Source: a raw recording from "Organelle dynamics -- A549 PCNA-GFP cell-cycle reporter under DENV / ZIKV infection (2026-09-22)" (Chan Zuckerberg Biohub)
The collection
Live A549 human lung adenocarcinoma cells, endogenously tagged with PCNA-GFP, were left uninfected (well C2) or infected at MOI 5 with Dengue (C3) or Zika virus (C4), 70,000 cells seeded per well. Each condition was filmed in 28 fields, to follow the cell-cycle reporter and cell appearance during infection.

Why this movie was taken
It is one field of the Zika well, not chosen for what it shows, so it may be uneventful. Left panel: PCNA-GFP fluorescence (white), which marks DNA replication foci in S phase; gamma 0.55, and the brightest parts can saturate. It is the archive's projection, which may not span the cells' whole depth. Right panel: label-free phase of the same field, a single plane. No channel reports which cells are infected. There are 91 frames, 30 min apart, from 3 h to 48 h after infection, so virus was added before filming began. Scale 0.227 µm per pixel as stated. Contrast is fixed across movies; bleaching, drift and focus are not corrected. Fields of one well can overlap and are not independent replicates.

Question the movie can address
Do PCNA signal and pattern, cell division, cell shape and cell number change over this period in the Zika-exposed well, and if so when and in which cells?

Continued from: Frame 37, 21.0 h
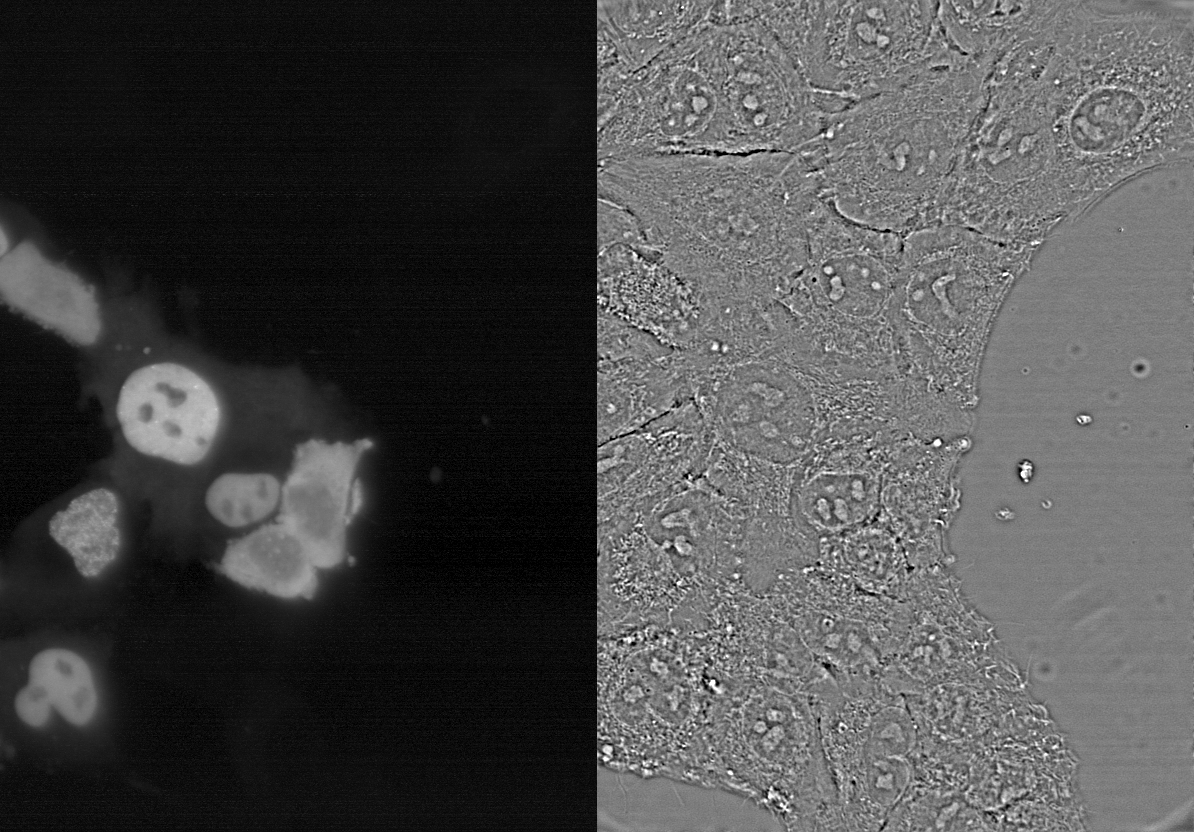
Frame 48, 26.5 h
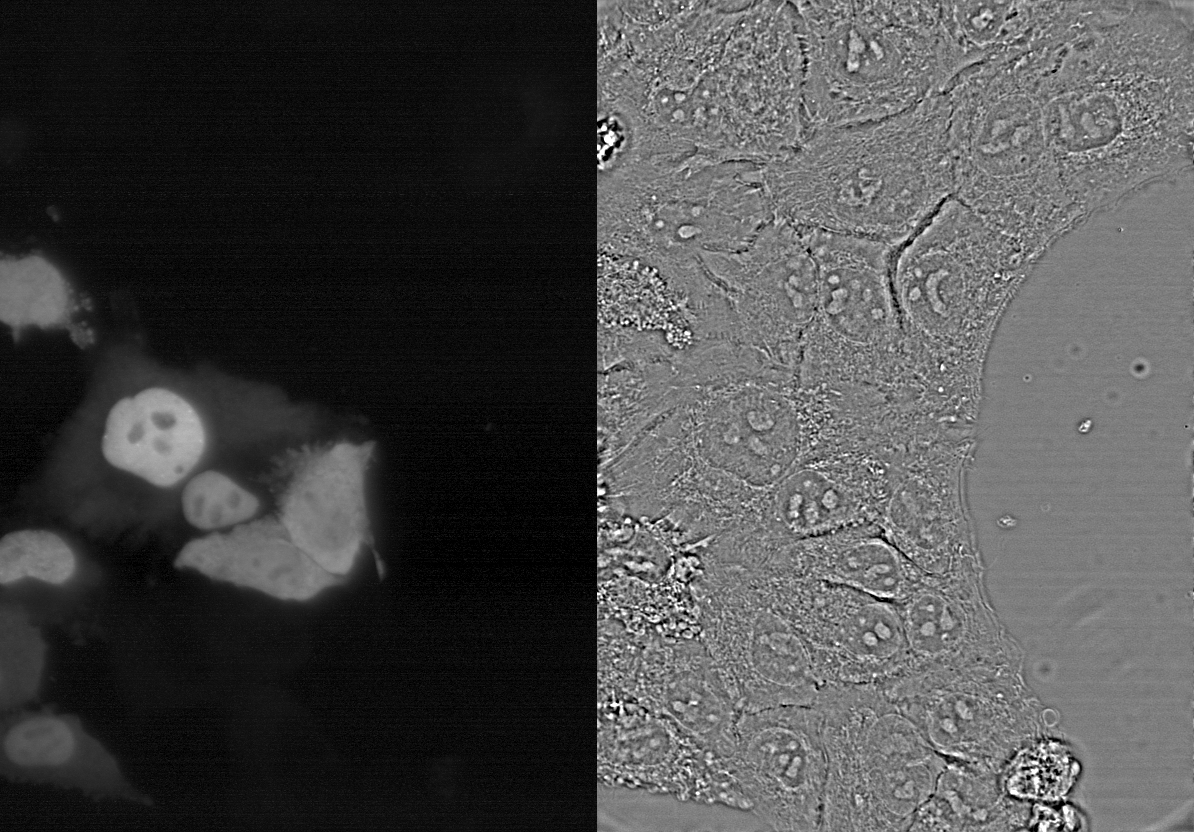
PCNA-labelled cells still divide, but the speed at which PCNA returns to daughter nuclei differs sharply between families. The lobed cell rounds up by 22.0 h with PCNA spread throughout, about 2 h after finishing S, and has split by 22.5 h. By 23.0 h both daughters hold a small nuclear excess, though much PCNA stays in the cytoplasm; in the one that remains in view the nucleus stands out clearly by 24.5 h. In the free-edge daughters, the dim nuclear areas only draw level with cytoplasm over 6.5 h after division, although nucleoli reappear. Their nuclei are therefore present but poor at importing or retaining PCNA. In other work Zika protease degrades the nucleoporins TPR, Nup153 and Nup98 [PMC7354628], but a similar delay in an uninfected division makes that only one possibility.

The re-entered daughter loses its foci between 22.5 and 23.0 h, about 10.5 h after they appeared. Its PCNA goes straight from fine foci to a smooth mottle without the large late-S clusters other nuclei showed, so replication may have faltered rather than finished; its cytoplasm becomes coarsely granular. Its sister and the largest nucleus stay uniform. The cytoplast shrinks and blebs again, holding PCNA. Low-GFP cells divide around 22.0 h. From 24.5 h, clumped refractile bodies appear at the sheet margin, probably dying cells whose origin is not seen.

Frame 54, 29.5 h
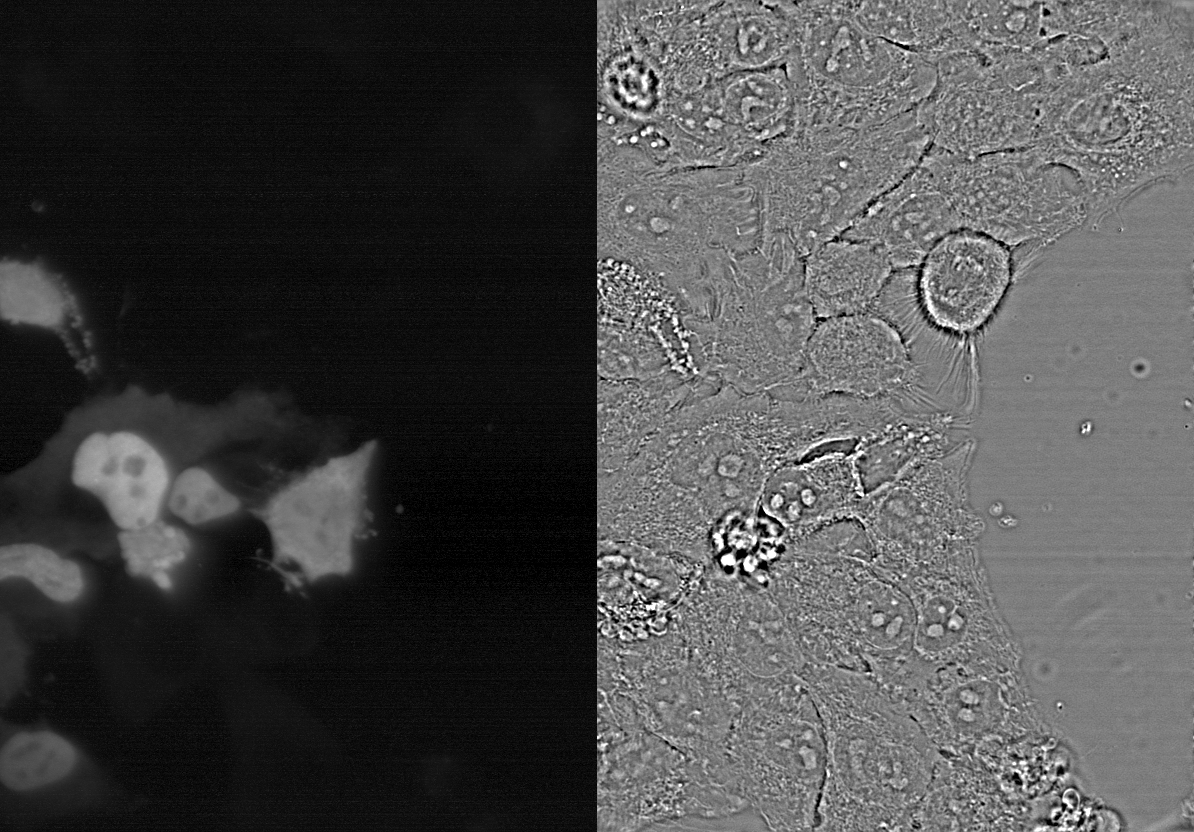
One daughter of the free-edge division now dies, abruptly and about 9 h after it was born. Until 28.5 h the lower daughter is spread, its PCNA still largely cytoplasmic; by 29.0 h it has collapsed into a heaving, blebbing mass, leaving adhesive remnants beside its sister, and by 29.5 h it is a refractile cluster. Sudden actomyosin contraction with PCNA still retained suggests apoptosis rather than early membrane rupture. Its failure to restore nuclear PCNA preceded death, but the sister shares that defect and stays spread, and infection status is unknown.

The lobed cell's daughter, in contrast, goes on clearing its cytoplasmic PCNA around a distinct nucleus, so slow PCNA return after division is not by itself fatal or permanent.

The largest nucleus becomes indented and elongated but stays uniform. Low-GFP cells are still cycling vigorously beside the dying one: one is rounded at 27.0 h, two more are rounded at 29.0 h, the upper already with separating chromosomes, and both have split by 29.5 h, when a third is rounded at the free edge.

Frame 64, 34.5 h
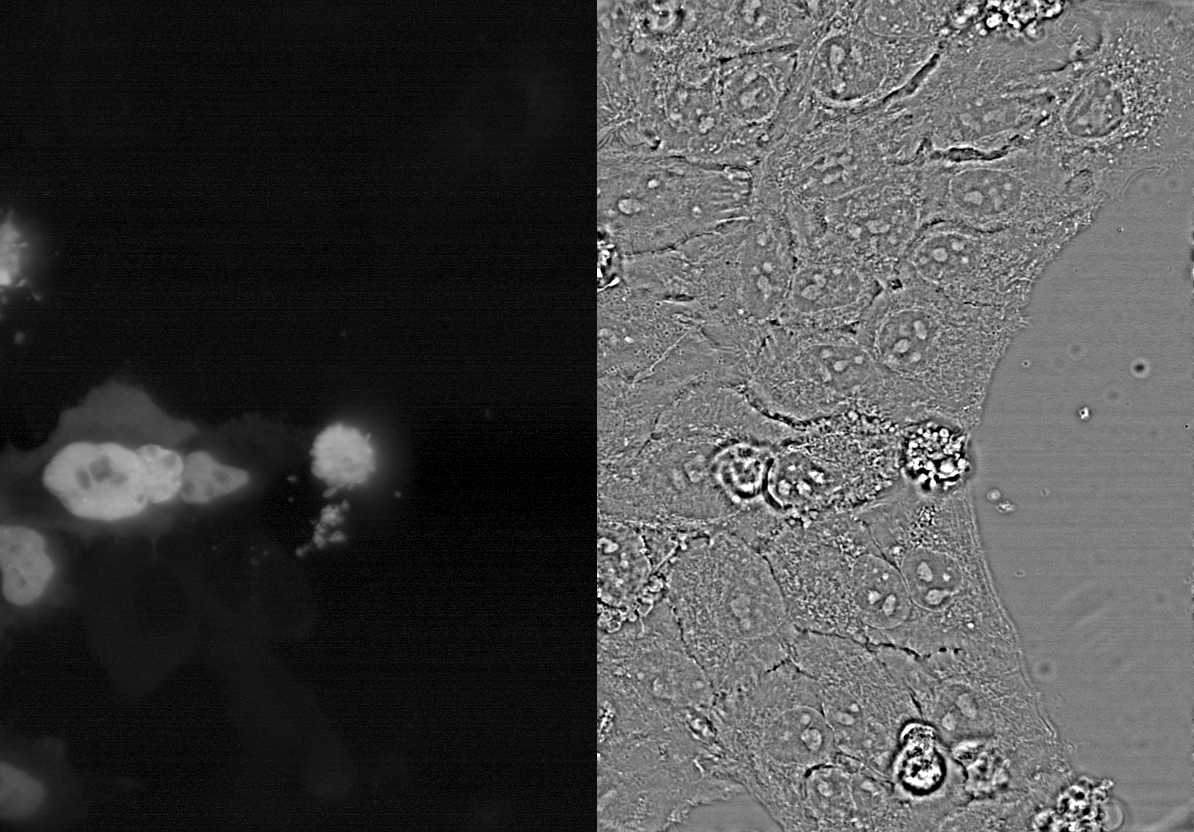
The second free-edge daughter now dies, about 14 h after birth and roughly 5 h after its sister, so both cells that failed to concentrate PCNA in their nuclei are lost. It narrows by 32.0 h, pulls back into a spiky body at 33.5 h, and by 34.0 h is a compact, blebbing ball beside adhesive remnants. That sequence suggests apoptotic contraction, with PCNA retained rather than leaked. The shared fate strengthens a link with their faulty division, though stress inherited from the mother or infection could explain both.

The cytoplast left by the 10.0 h mitosis collapses too, at the field edge: it contracts into a blebbing cluster by 30.0 h and is a spray of branched remnants at 31.0 h, about 20 h after it formed. If it truly lacks a nucleus, this contraction ran without new transcription, as apoptotic machinery can.

The first daughter's corpse reaches the largest nucleus and becomes a smooth-bordered, vacuolated body there; engulfment is possible, but overlap would look alike. That nucleus loses its indentation, so its deformation was reversible, and still shows no replication foci.

Among low-GFP cells, the rounded free-edge cell has divided by 30.0 h, leaving two new flattened nuclei, while new refractile bodies suggest further deaths.

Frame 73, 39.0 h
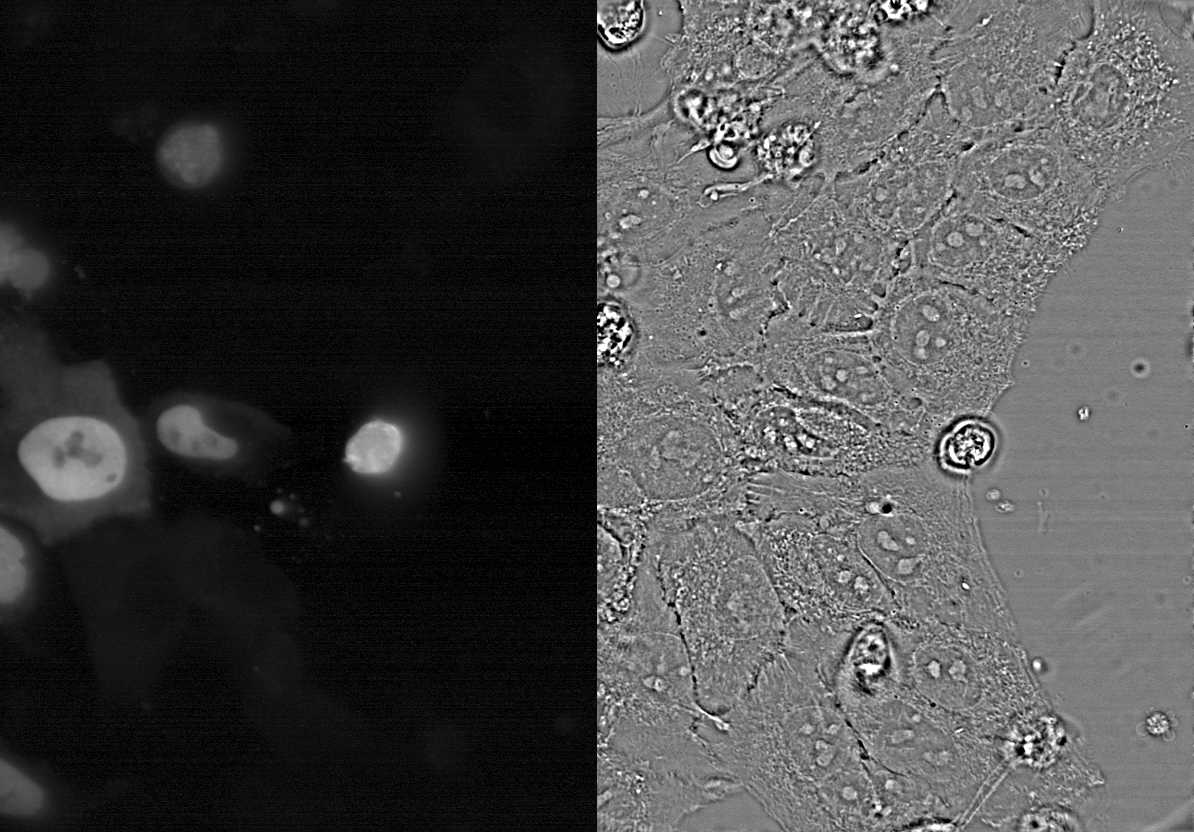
Cell loss now outweighs any visible division: no cell clearly rounds up and splits, while clumped refractile bodies gather in the upper sheet and bare substrate opens at its upper corner by 39.0 h. Dying or retracting low-GFP cells probably made that gap, though loose corpses move about, so their number is not a local death count.

The second free-edge daughter condenses from a blebbing ball into a smooth, refractile body by 36.0 h and keeps its PCNA through 39.0 h, consistent with apoptosis without gross membrane rupture.

The vacuolated corpse lies over the largest nucleus at 36.0 h, then leaves it and reaches the free-edge corpse by 37.5 h. My suggestion of engulfment is therefore weakened; it was probably loosely attached on top. It is gone by 39.0 h, and a similar body in the upper sheet may be it.

The largest nucleus stays uniform, without foci, consistent with prolonged arrest. The neighbouring cell, which is the 6.5 h division's daughter that never re-entered S, becomes bean-shaped in its nucleus but retains nuclear PCNA. Three uninfected fields hold few such corpses at these times, so the widespread death fits late Zika infection, though infected cells are not marked.

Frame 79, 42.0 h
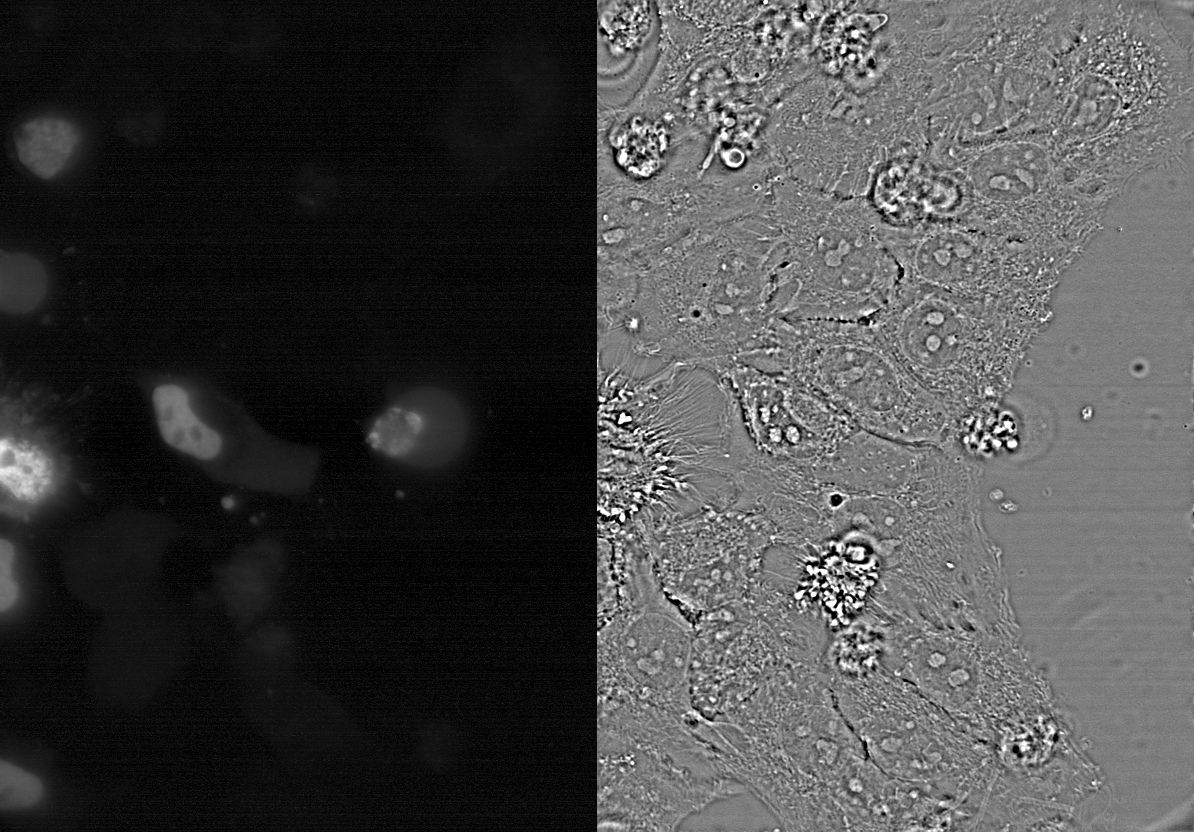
The long-arrested largest cell now dies abruptly: its nucleus still holds even, focus-free PCNA at 41.5 h, but by 42.0 h the cell has collapsed onto retraction fibres, with PCNA packed into a bright, blebbing mass. The half-hour collapse suggests apoptotic actomyosin contraction. It never visibly replicated or divided in about 38 h, so whatever arrested it may also have primed death, but infection remains unproven.

The second free-edge daughter moves into a later stage of death. At 40.0 h its compact corpse swells smooth blisters, and by 40.5 h one large, pale balloon holds dim, diffuse PCNA while bright remnants stay in the shrunken body. This fits secondary necrosis, with water entering and protein diluted, though the balloon still confines PCNA.

Division has not stopped: a faintly labelled cell rounds at 39.5 h and has split by 40.0 h. Two low-GFP cells probably die, at 40.5 and 41.5 h. The bean-shaped nucleus retains PCNA as its cell elongates.

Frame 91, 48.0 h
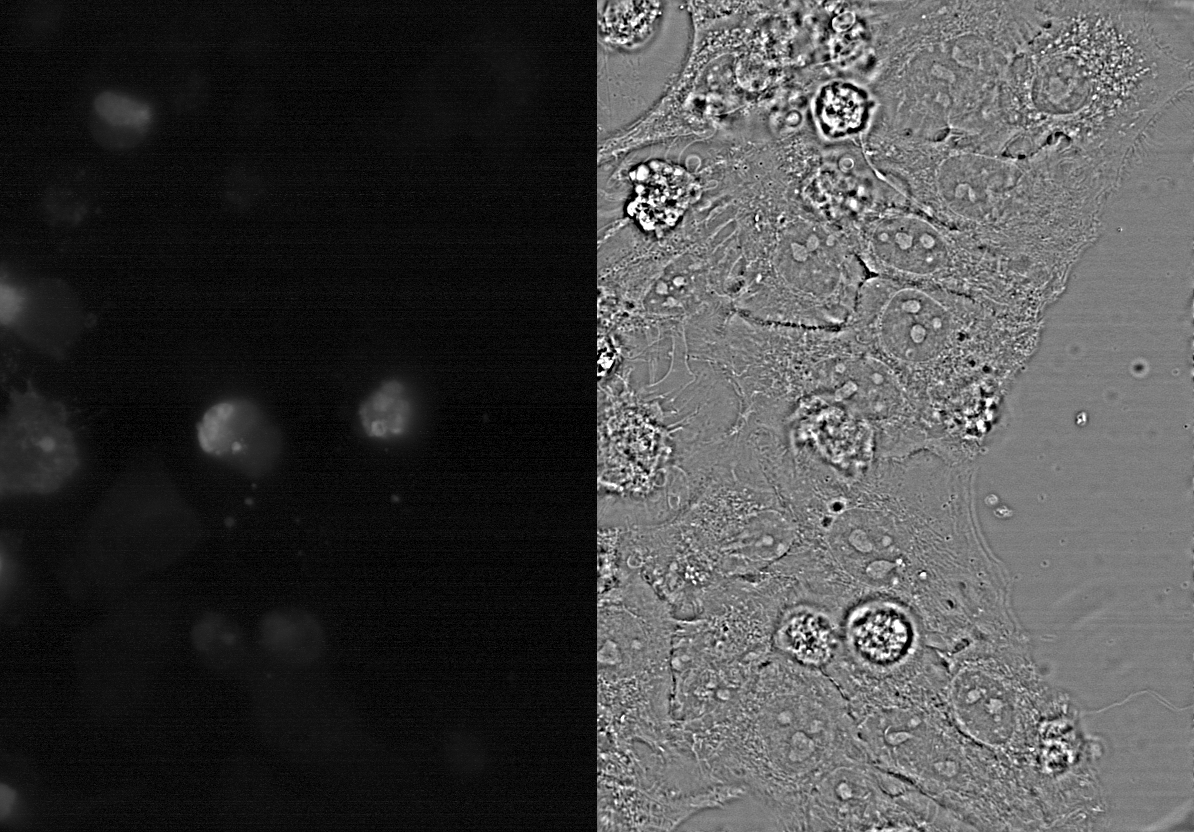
PCNA-labelled cells now die by more than one route, and none left in view shows replication foci or divides. The bean-shaped cell, the daughter of the 6.5 h division that never replicated, still has a distinct nucleus at 43.0 h as its body shortens. By 44.0 h it has collapsed with PCNA in a bright, lobed mass, and by 45.0 h it has a pale balloon that lasts to 48.0 h. This suggests apoptotic contraction followed by swelling, with the membrane still holding protein.

The largest cell differs. Its PCNA is packed in a compact nucleus at 43.0 h, but by 44.0 h only a dim, spiky remnant with one brighter spot remains, so its membrane probably ruptured and soluble PCNA escaped. That adds a lytic end to the apoptotic death I proposed. The free-edge corpse loses its balloon by 44.0 h, probably by bursting, yet keeps its brighter, perhaps insoluble, remnants.

Two low-GFP cells also collapse around 43.5 to 44.0 h. One then stays round without splitting, making death likelier than mitosis. Many low-GFP neighbours remain spread with intact nucleoli, so death is selective. In three uninfected fields few cells have died by 48 h and replication or mitosis continues, and others have seen A549 apoptosis at 48 h after a high Zika dose [work cited in PMC7349056]; infection is a likely driver, but an infection marker is needed to say which cells.

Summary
PCNA clamps DNA at replication forks, so its foci reveal S phase, and its spread through the cell marks nuclear envelope breakdown. From 3 to about 23 h after virus addition, PCNA-labelled A549 cells moved through ordered S-phase patterns and divided (6.5–7.0, 10.0–10.5, 19.5–20.0 and 22.0–22.5 h). One daughter of the first division re-entered S near 12.5 h and lost its foci near 23.0 h without a clear late-S pattern; its sister never replicated, nor did the largest cell in about 38 h. Division did not always restore normal daughters: the 10.0 h mitosis left a binucleate cell and a cytoplast, and after the 19.5 h mitosis both free-edge daughters kept PCNA in their cytoplasm. The free-edge daughters collapsed at 29.0 h and by 34.0 h, the cytoplast by 30.0 h, the largest cell at 42.0 h and the non-replicating, bean-shaped sister by 44.0 h. Contraction and blebbing with PCNA retained suggest apoptosis; later balloons or signal loss suggest secondary necrosis. Low-GFP cells divided repeatedly, and many stayed spread at 48.0 h, although others died. Three uninfected fields showed few deaths and were still replicating or dividing at 48 h, so Zika probably drives the late loss, but nothing here identifies infected cells.

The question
Partly answered. PCNA pattern, division and shape all change over time. Replication foci are plain at 3.0 and 9.0 h, are last seen in one nucleus at 22.5 h, and do not return in labelled nuclei in view. Low-GFP cells still divide freely until about 30 h, three of them between 29.0 and 30.0 h; afterwards one clear division remains, a faintly labelled cell splitting at 39.5–40.0 h. Collapse of PCNA-labelled cells runs from 29.0 to 44.0 h, leaving compact or ballooned remnants at 48.0 h. Cell number was not counted: divisions add cells, then deaths and a gap at the sheet's upper corner by 39.0 h indicate loss. Another field of the Zika well also gathered corpses, whereas uninfected sheets closed most of their gaps. Misplaced division and slow PCNA return also occurred in uninfected fields, so those are not signs of infection. Few labelled cells, bleaching, one well per condition and the missing infection marker limit this.

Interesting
1. Both free-edge daughters failed to concentrate PCNA in their nuclei for hours after division, then died. Import, envelope resealing or PCNA retention may have failed. I am fairly sure of the defect, unsure of its cause; the lobed cell's daughter recovered, and one brightly labelled uninfected pair was also slow, so high PCNA or the tag may contribute. An NLS reporter with lamin and nucleoporin imaging, plus viral antigen staining in infected and uninfected wells, would test it.

2. The PCNA-labelled cells I could follow to an outcome mostly died, while many low-GFP neighbours survived. Tagged cells in three uninfected fields kept cycling under the same imaging, so tag and light alone do not explain this; tagged cells might be more vulnerable to infection. Confidence is low because few cells were followed and they are clustered. Death could be scored against GFP level and viral antigen across all wells.

3. A low-GFP cell near the upper free edge, probably the same one throughout, has coarse granules around its nucleus by 34.5 h, and more by 48.0 h, without collapsing. These could be lipid droplets, lysosomes or virus-remodelled ER; vesicle-laden cells also appear in uninfected fields, so the granules need not be viral. The change is fairly clear, its identity unknown; organelle dyes with NS3 or dsRNA staining would distinguish them.

